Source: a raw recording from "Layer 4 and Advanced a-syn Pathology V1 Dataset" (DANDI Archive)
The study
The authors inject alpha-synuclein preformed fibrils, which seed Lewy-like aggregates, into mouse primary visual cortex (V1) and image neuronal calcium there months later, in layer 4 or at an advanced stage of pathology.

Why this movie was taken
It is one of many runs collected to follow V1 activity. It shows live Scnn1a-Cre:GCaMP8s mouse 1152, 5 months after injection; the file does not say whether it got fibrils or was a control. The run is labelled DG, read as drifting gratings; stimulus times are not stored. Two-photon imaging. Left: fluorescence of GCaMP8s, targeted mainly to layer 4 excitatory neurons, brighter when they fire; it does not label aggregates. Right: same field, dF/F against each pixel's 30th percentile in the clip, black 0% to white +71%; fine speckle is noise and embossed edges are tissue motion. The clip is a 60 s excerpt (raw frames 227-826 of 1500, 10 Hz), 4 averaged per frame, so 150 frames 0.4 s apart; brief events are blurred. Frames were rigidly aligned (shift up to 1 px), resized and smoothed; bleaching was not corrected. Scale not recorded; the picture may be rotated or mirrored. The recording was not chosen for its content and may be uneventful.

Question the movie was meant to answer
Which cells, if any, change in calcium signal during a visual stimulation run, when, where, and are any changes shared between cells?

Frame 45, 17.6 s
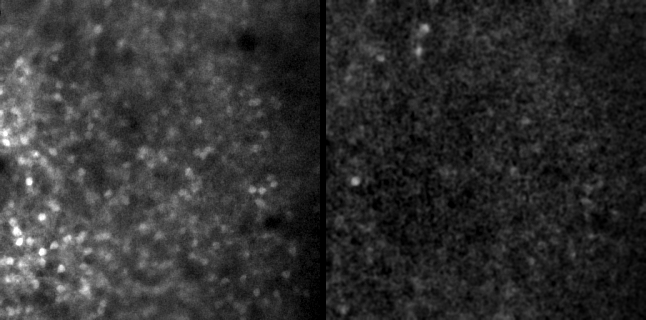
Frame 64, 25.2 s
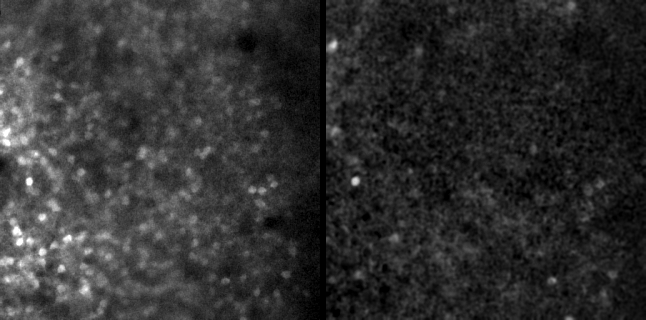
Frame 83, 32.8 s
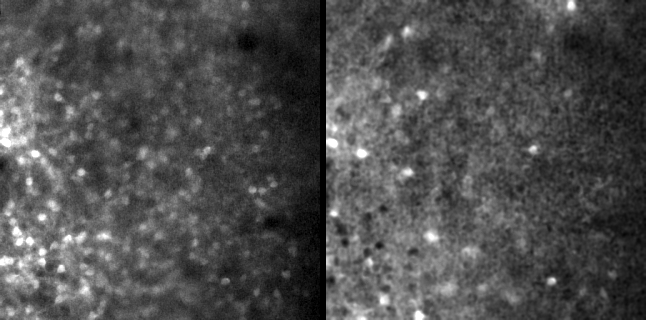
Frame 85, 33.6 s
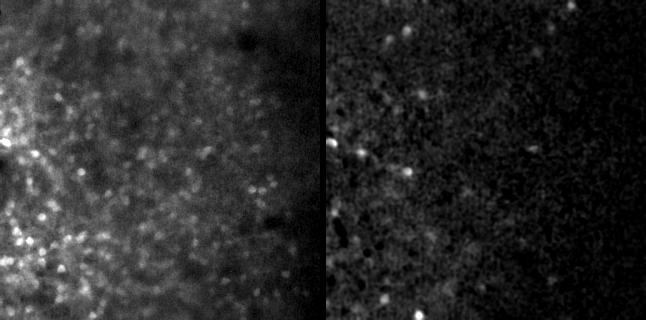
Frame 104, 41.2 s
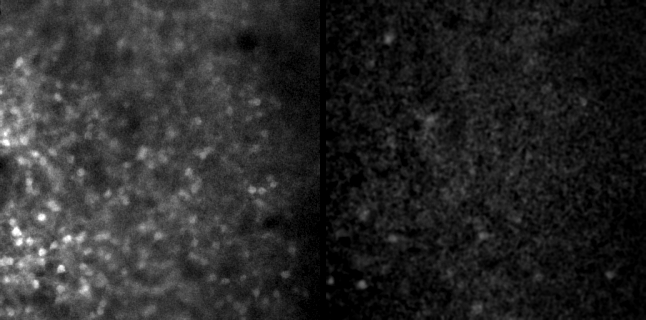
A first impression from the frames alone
The same small ensembles seem to return after about 32 s, or eight 4 s cycles. Seen: the four spots that stand out at the dense edge at 18.4 s appear to be the same four at 50.8 s. The long-active neuron, the corner cell and a soma low in the dense half are active together at 22.0 s and again at 54.4 s, the low soma much more strongly. One upper-edge neuron is bright at 17.6 s and at 49.2 s. These gaps are close to 32 s, and the long-active neuron's peaks at 18.8 and 22.8 s also map onto 50.4-54.8 s. Inference: an ordered series of eight conditions, such as eight directions of 4 s each, would give this and would let tuning be partly recovered without stimulus times. Against it: the three mid-field neighbours at 57.6 s have no partner event at 25.2 s, the long-active neuron is only weak near 58.8 s, and several other sets do not repeat. Slow state changes that reactivate one ensemble remain possible.

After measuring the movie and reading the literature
Brain cells follow a 4-second clock
In the mouse visual cortex, neurons brighten in 4-second steps during a visual stimulation run, and a few of them do so again about 32 seconds later, which would fit a repeated list of eight stimuli but is not proven by these one-minute clips.

Neurons in primary visual cortex are tuned: a cell fires to some gratings and not others. If gratings are shown in a fixed repeating list, the same cells should return together after one trip through it. The first reader saw hints of this at about 32 s.

The decisive test, all 1500 frames with the stimulus log, could not be run. In the 60 s clip the 32 s claim is suggestive only. After correcting for having searched all lags it is not significant (p = 0.16 and 0.29; five grating runs pooled, 0.11). Cell by cell, 32 s is the best lag in 22 of 123 cells, no more than 48 s (22), and it beats its neighbours in 42% of cells, as in the spontaneous control (43%).

Of the six named cells, three do behave as described. The low soma rises at 10, 22 and 26 s and again at 42, 54 and 58 s, though much more strongly the second time (0.31 v 0.80); the upper and lower edge cells agree. The corner cell answers most 4 s cycles, the long-active cell is dominated by slow change, and the top edge spot is barely above noise. So the reader saw overlapping, mostly broadly responsive cells, not fixed small ensembles.

What is solid is a 4.0 s clock. Population patterns resemble each other at multiples of 4 s in four of five grating runs, weakly in the fifth, and not in the spontaneous run of the same field. The phase of the clock agrees between runs when timed from recording start (p = 0.006), but not from clip start (p = 0.54), so excerpting and compression did not make it. Averaging four frames blurs events but cannot create it.

For a 32 s loop there is some support: it is the top population lag in four of five grating runs, tied with 36 s in one; the fifth peaks at 40 s. Side peaks at 12 and 20 s, adding to 32, recur across mice, and the pooled single-lag test gives p = 0.004. Each clip holds under two loops, and shuffling favours long lags, so I put a fixed list of eight at about 60%. That the conditions are directions is untested. A simple angular order looks unlikely, since 16 s is not special.

The record gives no stimulus protocol and no paper was found. Ordered, repeated gratings giving repeatable V1 responses are standard (PMC8397766). Nothing here bears on alpha-synuclein, since injection status is unknown.

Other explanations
1. Same 4 s stimulus train, order random or not repeating at 32 s, with the match a coincidence of few cycles: about 22%. For: corrected p values 0.16-0.29, per-cell counts, 48 s onset pairing. Against: the same top lag in four runs.
2. Fixed list of another length (10, 12, 16): about 10%. For: 40 s in mouse 1999, 48 s onset pairing. Against: 48 s similarity is low in main (0.028) and pooled.
3. Slow state changes reactivating an ensemble: about 6%. For: drift is strong and the long-active cell is dominated by it. Against: the 4 s comb and its absence without stimuli.
4. Motion, focus or brightness: about 2%. Brightness varies (CV 7%), but traces are ring-subtracted with the common mode removed; non-cell spots still carry about a third of the effect, compatible with out-of-focus neuropil or leftover brightness change.
5. Spliced, repeated or compressed frames: close to excluded (same processing gives no comb in the spontaneous run).
6. An alpha-synuclein effect: untestable, injection status not recorded.

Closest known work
Nearest: PMC8397766 (opened): mouse V1 two-photon, 12 grating directions 'presented in order for 2 s' with 4 s grey, sequence repeated 8 times; reliable cells repeat their responses. Same kind of result; differs in timing (72 s loop), a known protocol, and not a fibril study. What is left as new is only that the 4 s clock of this dataset can be read from the cells without a log.
PMC6971207 (opened): eight directions, 3 s with 5 s grey, pseudo-random within blocks; the study also uses Scnn1a layer 4 cells. Same number of directions as guessed here, different order and timing.
PMC7092962 (opened): in layer 4 nearly all cells respond to gratings; mostly 16 directions, 6.5 s with 13 s blank.
PMC9629826 (opened): reliability of V1 cells to randomised static gratings.
PMC8643497 (opened): fibril-seeded mice, somatosensory cortex, raised activity and synchrony; no V1 gratings.
PMC11785254 (opened): fibril-linked cortical dysfunction; no V1 grating imaging in the passages found.

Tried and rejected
The test that would decide it, similarity over all 1500 raw frames with the stimulus log, could not be run: only 60 s clips were available. Cell matching between the two grating runs of mouse 1152: different fields (r = 0.08). Folding by absolute cycle: no clear period. Summed-onset spectrum: 4 s not the leading period in any run. First coordinates for the long-active cell were wrong, corrected in a check. Max-over-lags and per-cell tests came out against 32 s.

